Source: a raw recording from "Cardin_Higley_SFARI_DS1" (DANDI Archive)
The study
MeCP2 regulates gene expression; its loss causes Rett syndrome and its excess MECP2 duplication syndrome. The authors used widefield calcium imaging in awake, head-fixed mice to compare large-scale neocortical activity in control, MeCP2 knock-down and MeCP2 overexpression animals.

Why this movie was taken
It is one recording of many, an excerpt from control mouse 02 (female, CRISPR MeCP2 control), not chosen for its content. No stimulus is listed. The dorsal neocortex, both hemispheres, is seen from above; the view may be rotated or mirrored. GCaMP (470 nm excitation) brightens with pooled activity of many cells per pixel; the authors corrected for blood-flow effects. Left: fluorescence, fixed contrast, gamma 0.7. Right: dF/F against each pixel's clip mean, -2.2% (black) to +5.1% (white), smoothed, dim and noisy pixels damped. Changes along the midline and rear veins are likely residual blood signal; mottling is noise. 200 frames, 0 to 59.7 s, 0.3 s apart, each averaging 3 raw frames (10 Hz); every 4th image line used, then enlarged. No motion or bleaching correction was added. Scale not recorded. Wheel speed (2 s means) is 0 until about 48 s, 1 cm/s at 48-50 s, then 9-16 cm/s to the end; face movement is 25-51 until 46 s, 43 then 56 over the next two bins, then 76-80.

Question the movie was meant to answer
How does the calcium signal vary across the dorsal neocortex over this minute, and does it vary with running or face movement?

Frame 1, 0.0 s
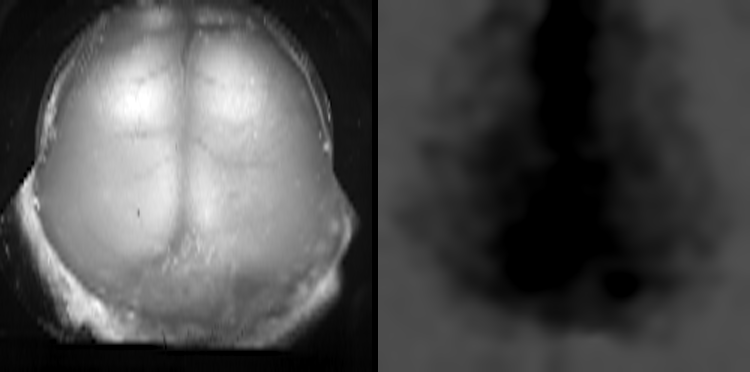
The two neocortical hemispheres of an awake mouse lie side by side here, separated by the midline with its large sagittal sinus, with frontal motor areas toward the narrow end and retrosplenial and visual areas toward the rear. In active neurons, calcium enters through voltage-gated channels and binds GCaMP, so each pixel pools the spiking and synaptic input of many cell bodies and much neuropil, weighted to the upper layers. Resting brightness, such as the bright paired frontal patches, reflects indicator expression and optics as well as activity, so dF/F is the better guide to change. In other work, running and facial movement accompany arousal, when cholinergic and noradrenergic inputs and motor-related signals shift activity across much of the cortex. This control animal, with normal MeCP2, gives a baseline for that coupling.

The mouse is now still, and its cortex sits below its average for the minute: both hemispheres are mostly below zero dF/F, roughly symmetrically, and lowest medially and toward the rear. That fits a quiet, low-activity state, perhaps with retrosplenial and medial visual cortex least active. The deepest trough follows the sinus and rear veins, however, so residual blood signal probably contributes there, and one frame cannot separate the two.

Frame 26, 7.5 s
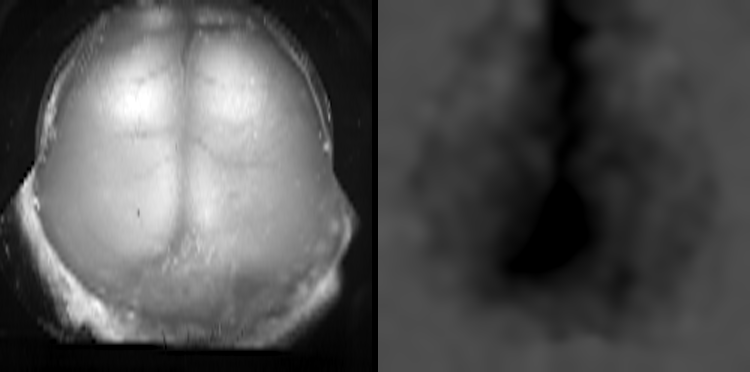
The still mouse's cortex fluctuates with its two hemispheres moving together, and its frontal motor areas then rise on their own. Both hemispheres climb from their initial low toward their mean for the minute at 2.1–2.7 s, fall back by 3.0 s to about -1.3% medially, and stay low with brief partial recoveries such as 6.3 s. At 6.6–6.9 s matching anterolateral frontal areas, probably motor, rise slightly above their mean while medial and posterior cortex stays about 1% below. By 7.2 s that rise has gone. With the wheel at zero, running cannot drive these changes; small face or mouth movements could contribute.

The shared swings probably reflect callosal and common thalamic input plus drifting neuromodulatory tone; in mouse barrel cortex, callosal coupling of the hemispheres is strongest during quiet wakefulness (PMC8253780). A small ripple that alternates from frame to frame across the whole tissue is probably aliased pulse or breathing, so the paired frontal event is the better neural evidence.

The trough along the sinus and its rear end shrinks and widens but never disappears, which strengthens the case for a blood contribution there.

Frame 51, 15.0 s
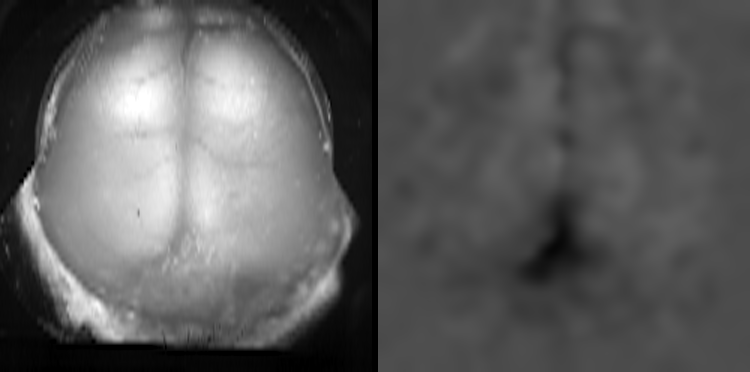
The cortex produces brief regional activations as well as shared swings, all while the mouse is still. From 9.3 to 9.9 s, matching anterolateral frontal, probably motor, areas in both hemispheres rise to about 0.6% above their mean while cortex behind them stays more than 1% below; the rise has gone by 10.2 s. At 12.6 s the pattern reverses: medial cortex farther back, probably retrosplenial and adjoining parietal or somatosensory areas, rises bilaterally by nearly 2% within 0.3 s while frontal cortex stays low, and is low again by 13.2 s. Most of the cortex then jumps to about its mean at 14.7–15.0 s, led by a medial frontal spot in one hemisphere.

Mirror-image timing suggests callosal or shared thalamic drive to separate networks; general arousal alone would not readily explain the alternation. Small face movements could contribute to the frontal event. The quiet between events argues against one wave travelling backward.

The frontal-over-posterior difference is therefore temporary. The midline trough narrows sharply, but its rear end persists, still consistent with blood signal there.

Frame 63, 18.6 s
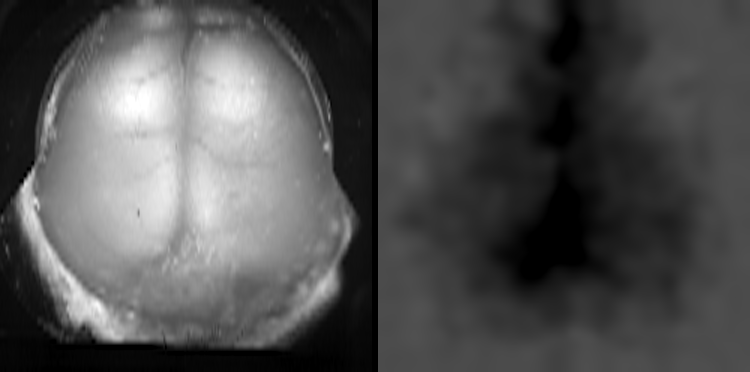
The cortex slides back into a low-activity state while the mouse stays still, so these swings do not need running. After a brief bilateral dip at 15.6 s, both hemispheres recover to about their mean by 16.5 s and then decline over about two seconds. The fall is deepest by 18.6 s in medial and posterior cortex, while anterolateral cortex stays nearer its mean. The frontal-over-posterior difference has thus returned, so it looks like a recurring pattern of rest.

The decline probably reflects fewer neurons firing together as shared thalamic, callosal or neuromodulatory drive weakens, with calcium being cleared and unbinding from GCaMP. Fading arousal is one possible cause, but the frames cannot show it.

Blood is a serious alternative here: the trough widens along the whole sinus as the cortex falls, and extra haemoglobin absorbs light. The fall extends well beyond the sinus into both hemispheres, which favours a neural component, but a spreading blood-volume change could contribute.

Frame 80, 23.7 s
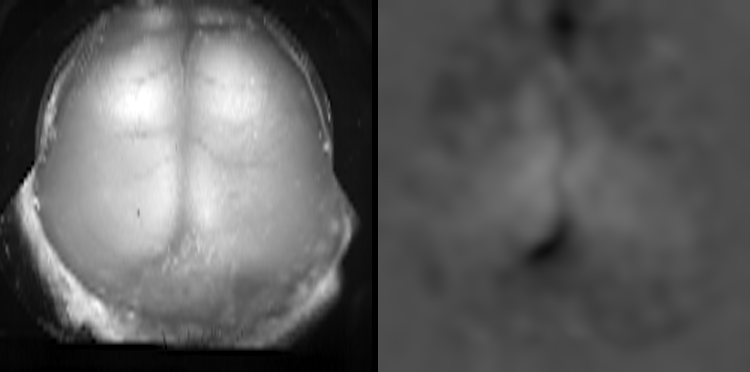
The still mouse's cortex produces a one-sided frontal activation and then a paired medial one. The cortex recovers partly by 19.5 s, with a small medial frontal rise mainly in one hemisphere, then falls broadly by 20.4 s and stays mostly low through 21.9 s. At 22.2 s medial frontal cortex of the opposite hemisphere, probably secondary motor, jumps to nearly 2% dF/F, joined by a weaker spot on the same side farther back and laterally; its mirror area barely responds. As it fades, anterolateral frontal areas rise slightly on both sides at 22.8–23.1 s. Medial cortex, probably retrosplenial and adjoining parietal or medial somatosensory areas, then rises about 2% in 0.6 s, to 1% above its mean in both hemispheres at 23.7 s.

The paired event repeats 12.6 s, so it looks like a recurring network state, probably recruited by callosal and shared thalamic drive. The one-sided event needs local or unilateral drive as well, perhaps a small movement. The shorter anterior-to-medial lag makes handover possible, but independent events fit too.

Such quick, local rises favour neural calcium over blood volume, although the trough at the sinus's rear end still looks vascular.

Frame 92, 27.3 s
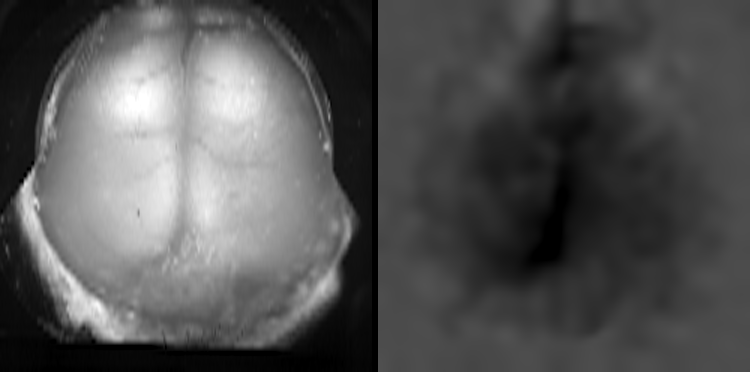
The mouse's medial cortex ends its brief activation and sinks into another low state, during which its frontal motor areas activate alone while the animal stays still. The fall has two phases: retrosplenial and neighbouring medial areas drop below their mean within 0.6 s, then medial and posterior cortex declines further, unevenly, from about 25.5 s to 27.3 s.

The fast phase probably reflects neurons ceasing to fire together, so that calcium is cleared and unbinds from GCaMP. The slower phase could be a continuing loss of shared drive, but blood volume rising after the activation is a real alternative, because the trough lengthens forward along the sinus as the cortex darkens.

Anterolateral frontal cortex, probably motor, does not follow. It is slightly raised in one hemisphere at 24.9 s, and at 26.4 s matching areas in both rise to about 0.7% above their mean, falling back close to it by 27.0–27.3 s. This resembles the paired frontal event at 9.9 s, so the frontal network probably has its own recurring drive; a small facial movement could accompany it. Blood may exaggerate the medial part of the contrast.

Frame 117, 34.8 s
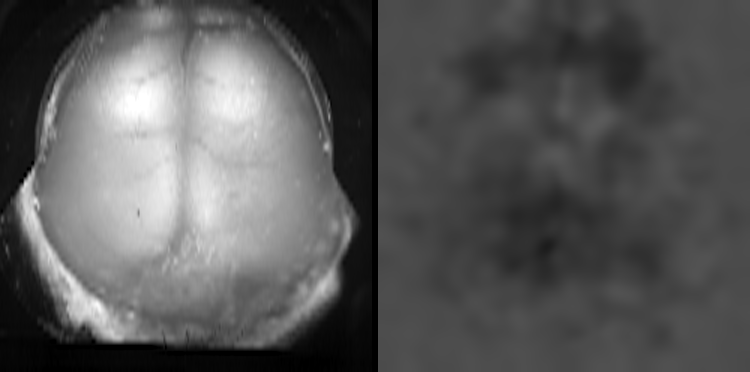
The mouse's frontal cortex switches from repeated activation to relative quiet while the animal stays still, so the frontal-over-posterior pattern is not a fixed resting state. Matching anterolateral frontal areas, probably motor, rise about 0.3–0.6% above their mean several times between 27.6 and 29.4 s. At 29.4 s medial cortex joins them, rising briefly above its own mean, but by 30.0 s it is low again. The frontal areas rise alone once more at 31.2 s and lose that rise by 32.1 s. Both hemispheres dip broadly at 32.7 s, frontal cortex included. Medial cortex returns to its mean at 33.0 s while frontal cortex stays low, and after another dip at 33.6 s the same split is present at 34.8 s.

Staggered recovery after shared dips suggests that frontal and medial networks, each coupled across the midline, are partly independent, probably through separate thalamocortical drive. Small facial movements could have contributed to the frontal rises.

The trough at the sinus's rear end is less fixed than I thought: it fades at 31.2 s, deepens at 31.5 s, fades by 32.4 s and returns with the dip. Changes this quick need more than slow blood volume; pulsation or light from neighbouring cortex could add to them.

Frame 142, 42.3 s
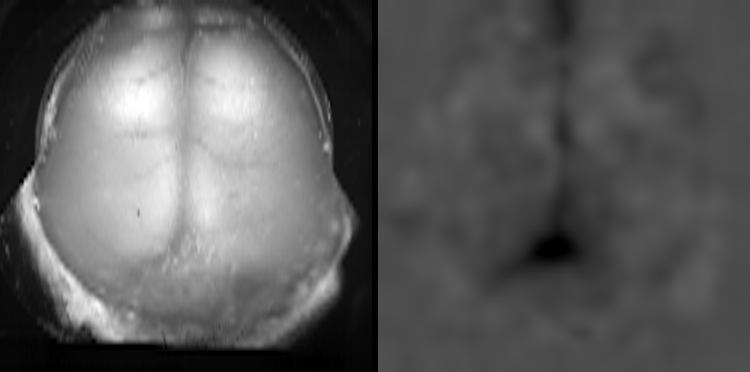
The still mouse's frontal and medial cortex activates briefly together, then most of the cortex settles into shallower swings. At 35.4 s both hemispheres rise, most strongly in paired medial frontal areas, probably secondary motor, where parts pass 1% dF/F, with medial cortex behind them about 0.5% up. By 36.0 s medial and posterior cortex has dropped about 0.5% below its mean, while anterolateral frontal cortex stays closer to its own. The cortex then hovers near its mean, with brief broad dips at 39.0, 39.6 and 40.8 s. At 41.7 s medial frontal cortex in one hemisphere rises alone to about 1.4% in places, more weakly on the other side, and most cortex is near its mean at 42.3 s. Joint activation at 35.4 s shows that frontal and medial networks can also be recruited together, probably by shared thalamic or callosal drive.

The sinus now separates from the cortex: its rear end and one adjoining vein darken at 36.0 s, fade by 38.4 s, then darken strongly by 40.8 s. At 42.3 s the sinus is dark along much of its length although the cortex beside it has recovered. Such a narrow, vessel-shaped change fits blood volume or oxygenation, and it weakens my use of the trough's growth as evidence that blood darkened the surrounding cortex.

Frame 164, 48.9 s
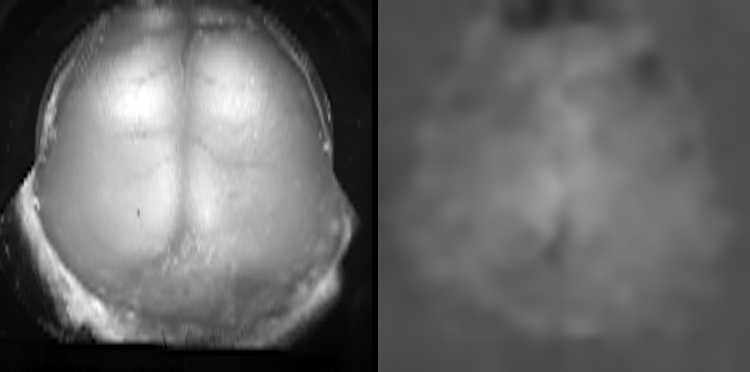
The mouse's dorsal cortex passes from weak, patchy activity to broad activation through two short bursts as movement begins. Paired frontal areas rise slightly at 44.1–44.4 s while posterior medial cortex is low, and anterolateral frontal cortex dips at 45.6 s, more in one hemisphere. At 46.5 s medial, probably retrosplenial and parietal, cortex rises on both sides to about 0.7% and falls back within 0.3 s. At 48.0 s nearly the whole cortex rises, medial areas to about 1.3%, and most of that is lost by 48.3 s. The cortex then climbs again, with medial areas reaching about 1.8% and anterolateral frontal cortex only 0.3% at 48.9 s.

Breadth sets the last two rises apart from earlier regional events and suggests arousal-linked neuromodulation plus motor and sensory signals. In other mice, cholinergic and noradrenergic axons across dorsal cortex become active before walking starts (PMC10238096). Face movement rises slightly in the 46–48 s bin, when the wheel is still at zero, so the 46.5 s burst precedes recorded running; 2 s bins cannot order the 48.0 s burst and the first wheel movement.

The sinus trough shrinks too, so blood may contribute there.

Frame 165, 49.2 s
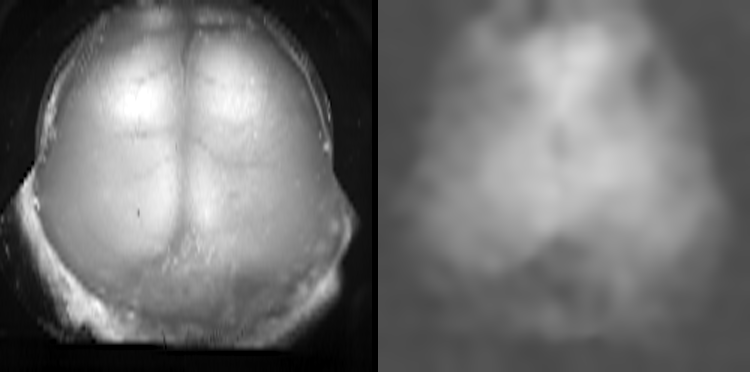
The mouse's cortex steps up sharply in both hemispheres: within 0.3 s, activation that was modest becomes strong. Medial frontal cortex, probably secondary motor, catches up and now matches medial parietal and limb somatosensory cortex at roughly 3% dF/F. Anterolateral frontal cortex rises at the same moment but only to about 1.6%. Visual areas reach about 2%, and the tissue behind the sinus's rear end, which may lie beyond neocortex, stays nearer its mean.

Such a rapid rise fits many neurons firing together and loading GCaMP with calcium, and is faster than blood volume usually changes. The frontal gain probably reflects motor commands or preparation, added to arousal-linked neuromodulation and sensory feedback. The brain surface shows no sideways shift here, so movement of the image hardly explains the rise across open cortex.

The wheel averages only 1 cm/s over 48–50 s, but a brief start of running could hide in that bin, so this step cannot be placed before or after the first stride.

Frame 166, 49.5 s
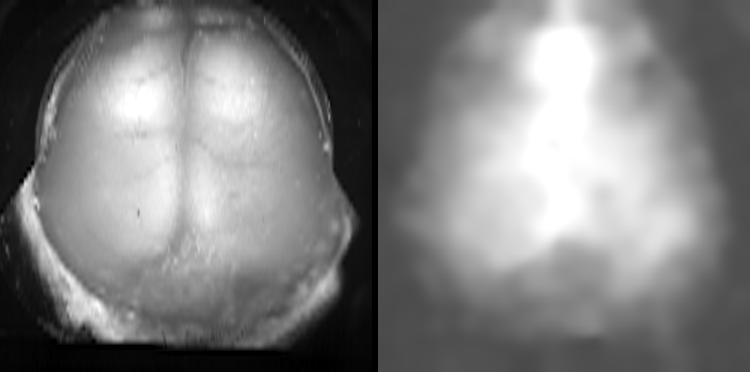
The mouse's cortex keeps activating, and within another 0.3 s its medial areas become the strongest on both sides. A band from medial frontal cortex, probably secondary motor and perhaps cingulate, back to retrosplenial cortex now reaches the display ceiling of about 5% dF/F in places. Parietal, limb somatosensory and visual areas climb to roughly 4%, while anterolateral frontal cortex reaches only about 2%, a smaller response rather than a later one. Movement-related motor signals and arousal-linked neuromodulation are probably recruiting these areas together, with calcium still loading GCaMP faster than it is cleared.

The brightest band also covers the sinus, which contains no neurons and was a trough during rest. Light scattered from the adjoining cortex could fill it in, and a blood change at movement onset could exaggerate this midline peak. The rear end of the sinus is still behind the neighbouring cortex, so its signal rises separately. Tissue behind the sinus, possibly outside neocortex, also rises to nearly 2%, hinting at a shared non-neural component. The gain across open cortex is safer evidence of neural activation.

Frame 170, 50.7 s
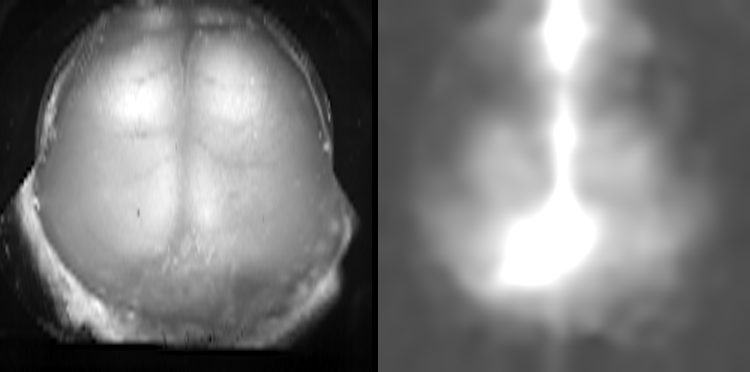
The mouse's cortical activation peaks and then falls back in open cortex, even as running gets going (12 cm/s in the 50–52 s bin). At 49.8 s medial cortex is above 5% and limb somatosensory and visual areas are about 4.5% in both hemispheres. By 50.7 s these areas have fallen to roughly 3%, and anterolateral frontal cortex from about 2% to 1%. The largest response therefore accompanies movement onset. Probably an initial burst of arousal-linked and motor input recruits many neurons together, then their synchrony or firing drops while calcium is cleared. In other mice, noradrenergic axons fire a burst as whisking starts and fade within 0.5–1.5 s, whereas cholinergic axons stay active (PMC10238096), which would suit this shape.

The sinus and its rear veins do the opposite: fluorescence at the sinus's rear end climbs from about 4% at 49.5 s to about 20% at 50.7 s as the cortex beside it falls. That delay and size point to blood rather than retrosplenial firing. In other mice, locomotion quickly lowers total haemoglobin in large veins near the sinus (PMC11931294), and less haemoglobin absorbs less light. Blood therefore probably inflates the midline signal, although neighbouring retrosplenial neurons could still contribute.

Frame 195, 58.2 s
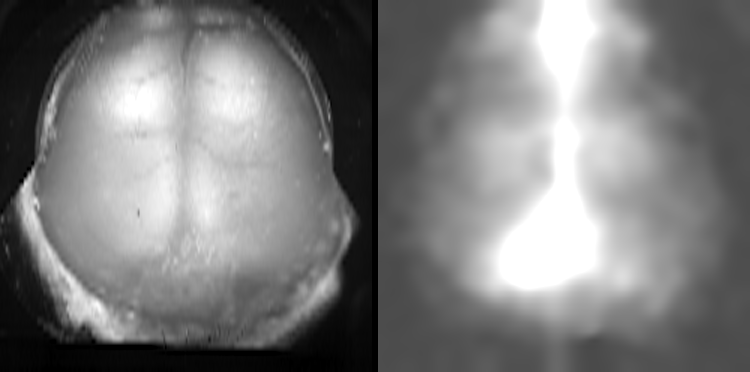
The running mouse's cortex settles into a sustained, fluctuating activation at roughly a third to three quarters of its movement-onset peak. Parietal and limb somatosensory cortex eases from about 3% dF/F to about 1.6% at 52.5 s, rebounds to about 3% at 53.7 s, and then swings between 2 and 3%, reaching about 3.4% in both hemispheres by 58.2 s. Paired patches behind the frontal areas, probably limb somatosensory cortex, stand out at 51.9 s and again at 57.0–58.2 s. Medial frontal cortex, probably secondary motor, rises in repeated bursts to about 3.6% from 55.5 s, while anterolateral frontal cortex stays between about 0.5 and 1.8%. Continuing arousal-linked input, motor signals and limb feedback probably keep these neurons firing above rest. The bursts at 56.7–58.2 s fall largely in the slowest running bin (9 cm/s at 56–58 s), so activity does not simply follow speed.

The sinus's rear region never leaves the ceiling; its bright area shrinks unevenly to a minimum at 56.4 s and expands by 58.2 s. That lasting signal fits a locomotion-linked change in venous blood, and its expansion alongside the cortex means shared contamination may inflate the late rise. The symmetrical patches away from the sinus are better neural evidence.

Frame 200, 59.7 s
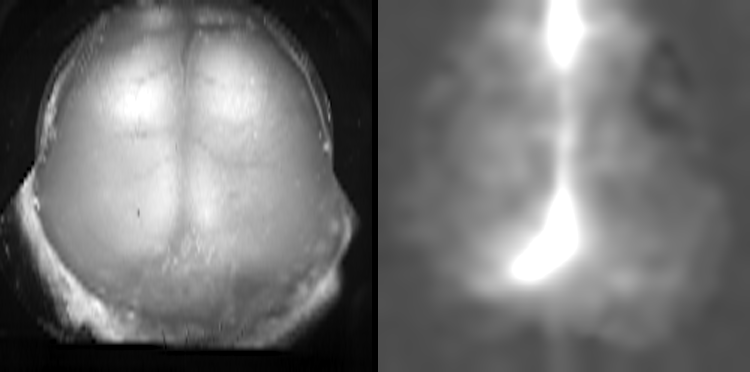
The running mouse's cortex drops back from its late rise but stays far above its resting level. Much of the fall comes within 0.3 s in both hemispheres, so the peak at 58.2 s was a brief fluctuation. The paired patches, probably limb somatosensory cortex, fade more gradually from about 3.4% to 1.8% dF/F by 59.7 s, when medial cortex is near 2% and medial frontal cortex, probably secondary motor, still near 2.6%. Shared drive probably weakens briefly while running-related input keeps many neurons active. A small lateral patch of anterolateral frontal cortex in one hemisphere dips slightly below its mean from about 59.1 s while its mirror area stays near 1%, perhaps a local loss of activity, though a vessel or edge effect is possible.

The sinus signal shrinks abruptly with the cortex, partly rebounds at 58.8 s, then narrows again while its rear stays at the ceiling, so residual blood signal may contribute to the shared fall.

Overall, the clearest cortex-wide activation accompanied movement onset, but regional swings also occurred at rest, and one bout cannot separate running from facial movement.

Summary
In this mouse's neocortex, calcium entering active neurons brightens GCaMP, so each pixel pools spiking and synaptic input from many cells. While the mouse was still (0 to about 48 s), both hemispheres rose and fell together, probably through callosal, thalamic and neuromodulatory coupling, and the resting level crept up by well under 1%. Low states occurred at 0, 18.6 and 27.3 s. Paired frontal, probably motor, areas rose separately at 6.6, 9.9, 26.4 and 31.2 s, medial, probably retrosplenial and parietal, areas at 12.6 and 23.7 s, and both together at 35.4 s. Medial frontal cortex also activated mainly on one side at 22.2 and 41.7 s.

Short broad bursts came at 46.5 and 48.0 s. As movement began, activation jumped at 49.2 s and peaked at 49.5–49.8 s at about 4–5% dF/F in medial, limb and visual areas, probably as arousal and motor signals recruited many neurons together. Anterolateral frontal cortex rose less, to about 2%. By 50.7 s open cortex had fallen to about 3%. During running it fluctuated mostly between 1.5 and 3.5%, and it ended near 2% in medial and limb areas. The sinus turned from dark to very bright and stayed bright, so midline values are unsafe.

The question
The movie answers partly. Cortical calcium clearly varies: mirror-image regional swings at rest (9.9, 12.6, 23.7, 26.4, 31.2 s), one-sided frontal events (22.2 s), low states (0, 18.6 s), then a cortex-wide burst at 49.2–49.8 s. The burst coincides with movement onset, and open cortex stays well above its resting level during running (50.7–59.7 s). Another recording from this mouse likewise shows a cortex-wide rise as running starts and a return to low values at rest. Activity does not simply track speed, however: the largest response comes at onset, and the late bursts at 56.7–58.2 s fall largely in a slower bin. Resting swings, and the 46.5 s burst with the wheel at zero, show that running is not required. Running and face movement increase almost together, in 2 s bins and in one bout, so their effects and order cannot be separated. Residual blood signal may inflate the response, especially medially.

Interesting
1. Frontal and medial networks often activate separately at rest, each in both hemispheres (9.9 versus 12.6 s; 23.7 versus 26.4 s), yet together at 35.4 s and one-sidedly at 22.2 s. They could be partly independent callosal or thalamocortical networks. Confidence is high for the pattern in this minute, low for the mechanism. Long recordings with frame-rate face tracking, then callosal or thalamic silencing, would test this.

2. Open cortex responds more at movement onset than during sustained running (49.8 versus 50.7–59.7 s). A noradrenergic burst on top of lasting cholinergic drive, as seen in other mice during whisking (PMC10238096), would fit; so would adaptation. Confidence is moderate for this bout, low for cause. Many aligned bouts, with acetylcholine or noradrenaline sensors and single-cell imaging, would help.

3. The sinus signal reverses with running, grows while the cortex falls (about 4% at 49.5 s, about 20% at 50.7 s at its rear end) and remains high. The brain surface shows no sideways shift, so a fall in venous haemoglobin, as reported in large veins at locomotion onset (PMC11931294), or a poorly fitted blood correction is likelier than displacement, although a change in depth is possible. Confidence is high that it is not neural firing alone, low about its source. Reflectance imaging and calcium-insensitive fluorescence controls would separate these.

